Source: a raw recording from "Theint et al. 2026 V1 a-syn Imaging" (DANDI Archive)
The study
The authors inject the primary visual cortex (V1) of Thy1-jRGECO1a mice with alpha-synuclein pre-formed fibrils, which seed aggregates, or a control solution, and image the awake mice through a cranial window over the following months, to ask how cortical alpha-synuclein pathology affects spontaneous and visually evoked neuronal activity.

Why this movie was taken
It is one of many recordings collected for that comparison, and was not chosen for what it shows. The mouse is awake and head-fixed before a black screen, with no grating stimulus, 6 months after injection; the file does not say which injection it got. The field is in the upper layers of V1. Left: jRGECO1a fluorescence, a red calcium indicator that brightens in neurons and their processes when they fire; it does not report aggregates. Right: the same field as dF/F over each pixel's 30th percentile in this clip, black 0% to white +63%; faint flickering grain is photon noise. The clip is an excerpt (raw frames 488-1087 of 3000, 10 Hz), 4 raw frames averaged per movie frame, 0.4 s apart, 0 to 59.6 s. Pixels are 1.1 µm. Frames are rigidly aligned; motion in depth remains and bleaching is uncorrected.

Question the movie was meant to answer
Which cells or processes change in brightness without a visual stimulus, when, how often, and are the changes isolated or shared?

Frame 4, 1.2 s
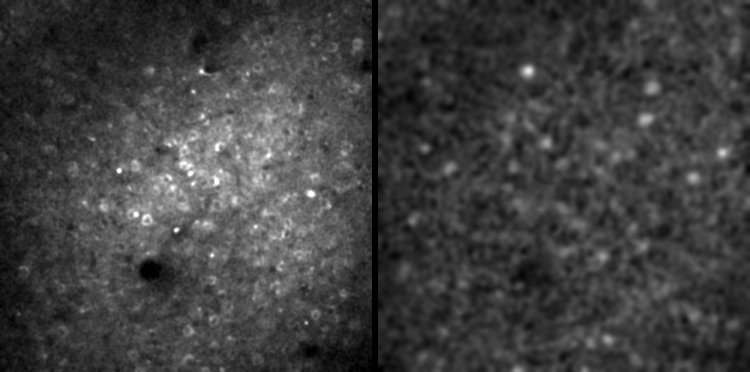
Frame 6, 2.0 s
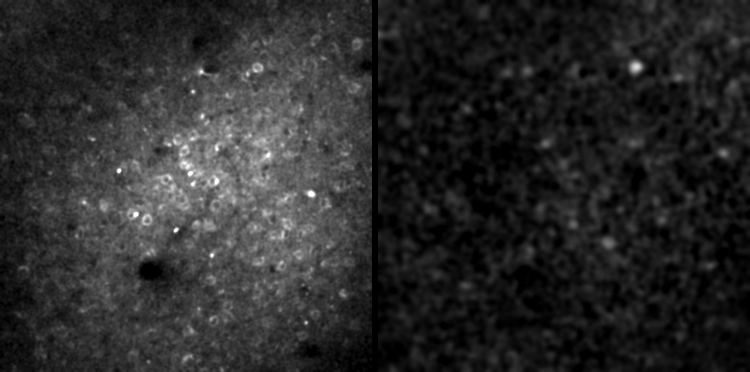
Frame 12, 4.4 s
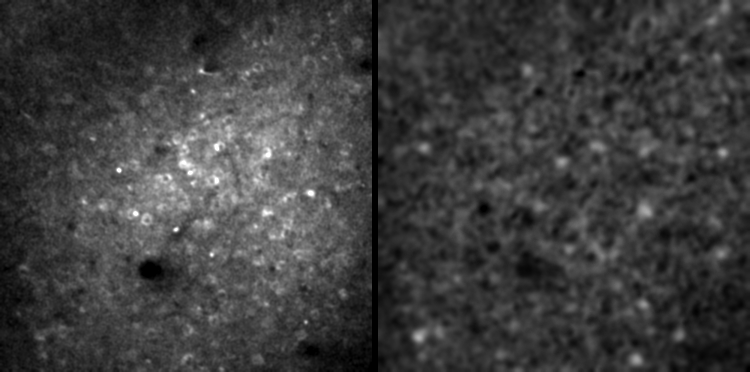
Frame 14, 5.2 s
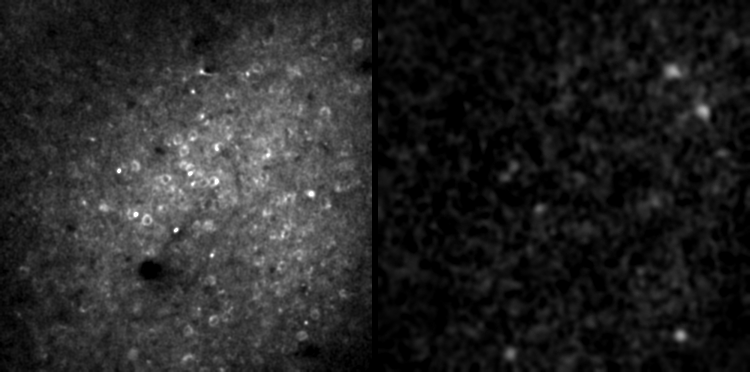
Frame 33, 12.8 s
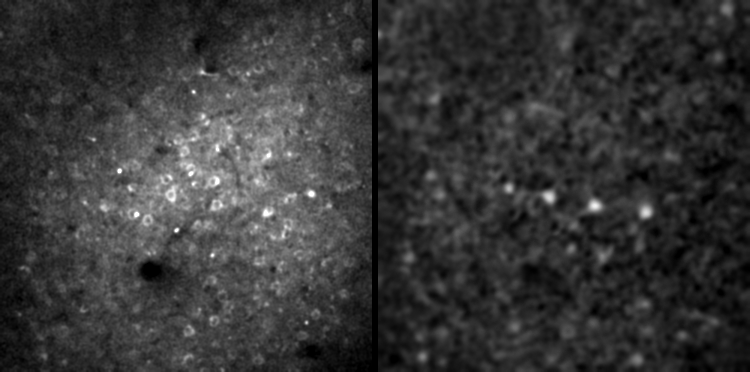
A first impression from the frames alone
A lower-left neuron is raised around most of the big shared neuropil rises: a candidate strongly population-coupled cell. Seen in the frames: what appears to be the same lower-left site is raised faintly at 1.2-1.6 s, then at 4.4-4.8, 16.8, 29.6, 50.0-50.8 and 54.4 s. These times include four of the five largest neuropil rises (1.2, 4.4, 29.6 and 50.0 s; not 51.6 s) and the shared somatic event at 16.8 s. The activity at 1.6, 16.8 and 54.4 s, with the plane steady or settled, makes it likely that the 50.0 s response was firing and not only entry into the plane. Established knowledge: cortical neurons differ widely in how strongly they follow the local population. Inference: most active cells here ignore the volleys, so a cell that follows them would be a distinct type, perhaps driven by the arousal or long-range input behind the volleys. The notes treat its appearances as separate events.

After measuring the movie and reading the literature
A busy neuron loosely following background brightenings
One frequently firing neuron in a mouse's visual cortex began to brighten at four of the five largest brightenings of the surrounding tissue, but those moments also show possible brain movement, and with such frames removed the cell is only average among 150 sites.

The test that matters most is weak. All five largest neuropil rises fall in the 30% of frames that match the reference image worst. Keeping the best-matched two-thirds, the cell's correlation with distant neuropil drops from 0.385 to 0.19 (p=0.089) and its rank from 5th to 71st of 150 sites. Judging match only on quiet pixels gives 0.22 (p=0.044, rank 45). Random subsets of 100 frames never fell to 0.19 in 2000 draws, so lost data is not the reason. Strong coupling is therefore not established by the first reader's own test. Movement is also what real arousal would bring, so a biological link is not excluded.

The cell itself is real. A ring-shaped soma brightens at one fixed place at every time listed and disappears between. After subtraction of local neuropil it has 14 event onsets in a minute, up to 1.14 above baseline, eight of them unlisted. It ranks 13th of 150 for activity. Several events come with a normal plane (1.6, 4.8, 17.2, 20.8 s), and displaced frames at 30.0-30.8 s do not show it, so the firing is not merely entry into the plane.

Over all frames it follows the background more than chance. It starts at four of the five largest rises; at the fifth (51.6 s) it is still decaying. Shifted traces average 1.45 matches of five (p=0.007). The two halves of the clip agree (0.41 and 0.38), and the link survives removal of 29.6 and 50-52.4 s (0.32, p=0.007) and of the five top rises (0.28, p=0.022).

It is not a type apart. Coupling over 150 sites forms one hump; spots without detected cells already average 0.13 with a maximum of 0.47, so part of every value is stray neuropil light. One subtraction variant was not significant (p=0.119). Response size does not track rise size, and four clear rises are missed. In the only other movie of this field the cell is active but ranks 56th of 156 (r=0.15), or 115th of 150 at matched sites; gratings were shown there, so this is an imperfect repeat.

The source paper could not be opened; its record is silent. Diverse population coupling is already reported for mouse visual cortex (PMC7224697), and a continuum, with some cells changing by condition, in monkey V1 (PMC13171287). 

Conclusion: one busy neuron with modest, movement-confounded coupling, an ordinary member of a known continuum. Arousal drive, cell class and any effect of alpha-synuclein are untested.

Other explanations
1. Movement or depth shift makes most of the excess coupling (about 28%). For: neuropil anticorrelates with similarity (-0.58; -0.41 using only quiet pixels away from the cell), the cell does too (-0.30; -0.20); r is 0.49-0.63 in low-similarity frames but 0.19-0.25 in matched ones; random subsets of 100 frames give 0.27-0.47 and none of 2000 falls to 0.19, so the loss is not only lost power; the 29.6 and 12.8 s rises last one frame at low similarity. Against: a weak link remains in quiet-pixel matched frames (r=0.22-0.25, p=0.030-0.052); displaced frames at 30.0-30.8 and 52.4 s do not show the cell; several events are in normal-plane frames. Real arousal volleys would also come with movement, so this test cannot separate the two fully.
2. Incomplete neuropil subtraction (about 10%). 150 control spots have mean r=0.133, 95th percentile 0.309, maximum 0.47; the target passes the 95th percentile, not the maximum. With weight 1.2 and no high-pass, clipped, the target is not significant (r=0.14, p=0.119). The visible ring rules this out for the events themselves.
3. Chance or post hoc choice of a busy cell (32 active frames, 13th of 150; about 7%).
4. Events from different cells: excluded by the fixed ring.

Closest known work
Nearest opened: PMC7224697 (passages): two-photon data from 15,281 mouse visual-cortex neurons show diverse population coupling. Same: single-cell calcium versus mean activity. Differs: mean of cells rather than neuropil, not an alpha-synuclein study. Nothing is left as new beyond one more example. 
PMC13171287 (passages): macaque V1/V4 soloists and choristers are extremes of a continuum; coupling is similar on average in spontaneous and driven activity but some cells change with condition. Differs: electrophysiology, monkey. 
PMC6557841 (passages): neuron-network coupling by cell subtype in mouse V1. 
PMC5519560 (passages): V1 neuropil coherent over 200 µm; neuropil contaminates somata. 
PMC8643497 (passages): fibril-seeded mice show raised synchrony during whisking but not at rest; somatosensory cortex. 
PMC9803349 (passages): network-correlated inputs on spines in visual and retrosplenial cortex; synapses, not somata. 
PMC4449271 (Okun 2015): tried, not in the collection. PMC6450901: abstract only.

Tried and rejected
Fixed neuropil weights 0.7, 1.0, 1.2: rank swung from 64 to 1 and one variant was not significant, so a per-cell fitted weight was used. Different cells: rejected. Plane entry as the sole cause of the events: rejected for most of them. Scaling with rise size: none. Matching rec_16235704, also mirrored or rotated: no match. Across 150 sites, coupling in the main clip predicts that in the gratings clip (r=0.52, partly shared contamination), and clip halves agree at r=0.34, so coupling is partly a site property, but the target does not keep its rank. 
Processing: 4-frame averaging (0.4 s) blurs timing and can make events look simultaneous; rigid alignment leaves depth motion; the excerpt holds only five large rises; 8-bit saturation understates the 50 s peak. None of these can create the ring-shaped events, but depth motion can inflate the coupling. The 10 Hz, 3000-frame test could not be run.

